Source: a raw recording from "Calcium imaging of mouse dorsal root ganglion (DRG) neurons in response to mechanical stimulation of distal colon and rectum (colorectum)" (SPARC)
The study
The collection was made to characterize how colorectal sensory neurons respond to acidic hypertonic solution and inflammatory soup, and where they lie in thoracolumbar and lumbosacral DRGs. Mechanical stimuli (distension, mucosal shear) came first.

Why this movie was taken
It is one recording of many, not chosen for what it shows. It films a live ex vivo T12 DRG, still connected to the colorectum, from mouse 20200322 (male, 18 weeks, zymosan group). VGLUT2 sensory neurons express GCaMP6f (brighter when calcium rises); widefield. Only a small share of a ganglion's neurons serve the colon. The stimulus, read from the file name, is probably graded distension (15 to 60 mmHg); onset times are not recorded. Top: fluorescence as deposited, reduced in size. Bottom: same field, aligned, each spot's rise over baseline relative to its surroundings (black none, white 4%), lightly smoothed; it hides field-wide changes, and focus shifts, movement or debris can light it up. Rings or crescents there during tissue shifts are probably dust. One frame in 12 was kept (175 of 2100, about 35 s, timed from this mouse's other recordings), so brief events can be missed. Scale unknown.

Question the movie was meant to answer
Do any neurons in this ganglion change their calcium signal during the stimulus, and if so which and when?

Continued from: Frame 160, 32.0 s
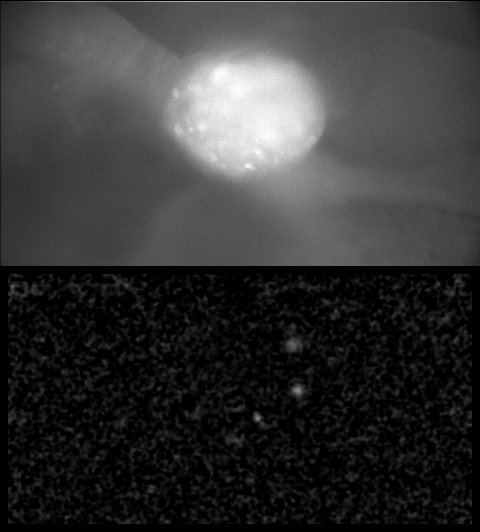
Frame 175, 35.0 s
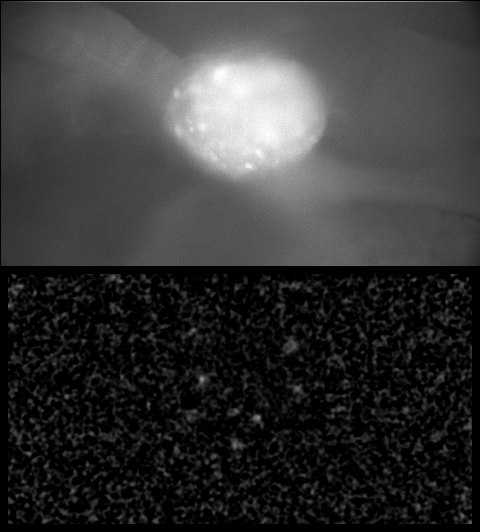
The fourth neuron probably passes the peak of a calcium transient here. It is brightest around 32.4 to 33.0 s, about 3.4% over baseline, then fades to roughly 40% of that at 35.0 s, as expected if firing slows and clearance by pumps and organelles overtakes entry. The third declines too but keeps about a third to a half of its peak, so neither has fully cleared.

A fifth neuron near the ganglion's lower edge probably fires next: its faint patch brightens from 33.0 s, peaks near 34.2 s at about 4% and is down to half by 35.0 s. No dust arcs return, so dismissing this site as displacement looks too firm, although tissue-edge movement could still contribute. A spot inward from the crowded margin emerges by 34.4 s and is still rising at the end. It lies at the place of the small spot of 14 to 17 s, so it may be the same neuron firing again. The second candidate's point stays near 3%, as a calcium plateau or a focus offset would.

The third, fourth and probably fifth neurons thus rise in sequence late in the recording, mostly after the ganglion has returned. Their order need not reflect pressure thresholds; spontaneous firing would also explain it.

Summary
The ganglion houses sensory somata whose peripheral axons can carry colonic signals. Spikes invading a soma open voltage-gated channels, calcium enters, and GCaMP6f brightens until pumps and organelles clear it.

Most visible somata showed no convincing response. A margin neuron probably fired three bursts of about 4-5%: from 0.8 s (peak 4.8 s, cleared by 9 s), from 9.3 s (peak 10.1 s) and from 14.3 s (peak 15.9 s). Allowing for fixed dust and small shifts leaves all three. A second neuron, deeper in, rose at 11-13 s and held 2-3% to the end.

A third, across the ganglion, rose weakly at 2.8-4.4 s and more strongly from 29.0 s, fading after 31.0 s. A fourth rose at 31.6-32.4 s and was fading at 35 s. A fifth site peaked near 34.2 s. A small spot inward from the margin rose at 14-17 s and again from 34.4 s.

The ganglion was displaced in growing episodes, slightly at 6.6-8.4 s, then at 13.5-17, 18.7-23.4 and 25.1-30 s, producing dust arcs.

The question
Yes for calcium changes, but not shown for distension. The strongest cases are the margin neuron (0.8-9, 9.3-13 and 14.3-18 s), the third (29.0 s on) and the fourth (31.6-35.0 s). The second, a plateau from about 13 s, survives each return of the tissue and is probably calcium, though a focus offset confined to that soma is possible. The fifth (33.0-35.0 s), the third's early flicker and the small inward spot are weaker.

No onset times are recorded, and the firing does not follow the displacement consistently. The margin and third neurons first fired before any displacement, and the fourth and fifth after the last one. Only the margin's third burst and the small spot coincided with one, and neither clearly repeated in the larger ones. Spontaneous firing therefore remains at least as likely as distension.

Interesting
1. Displacement may reveal the hidden stimulus. It grows stepwise, and almost the same profile recurs at the same times in another distension recording of this ganglion at a different focus, whereas its shear recordings show a single pulsing episode. A related preparation used 5 s steps of 15 to 60 mmHg [PMC6513768]. I am fairly confident that it tracks the protocol, less that it gives exact pressures; synchronized pressure would test it.

2. The third and fourth neurons fired in the same order during mucosal shear, at about 23-29 and 27-30 s, roughly ten seconds after the flow-linked movement ended. Both may be active regardless of the mechanical stimulus. Inflammatory pain models show spontaneous DRG calcium transients that a nerve block silences [PMC11017743]; stimulus-free recording and nerve block would separate these, and retrograde tracing would show whether the cells serve the colon. The order rests on one pair of recordings.

3. The third neuron's signal was nearly twice as wide as the margin neuron's, and it lacks a sharp raw outline, so it probably lies below focus and a widefield count may miss active deep neurons. I am moderately confident about the blur, less about the depth. Volumetric two-photon imaging with a calcium-insensitive reference label would separate depth, focus shifts and calcium.

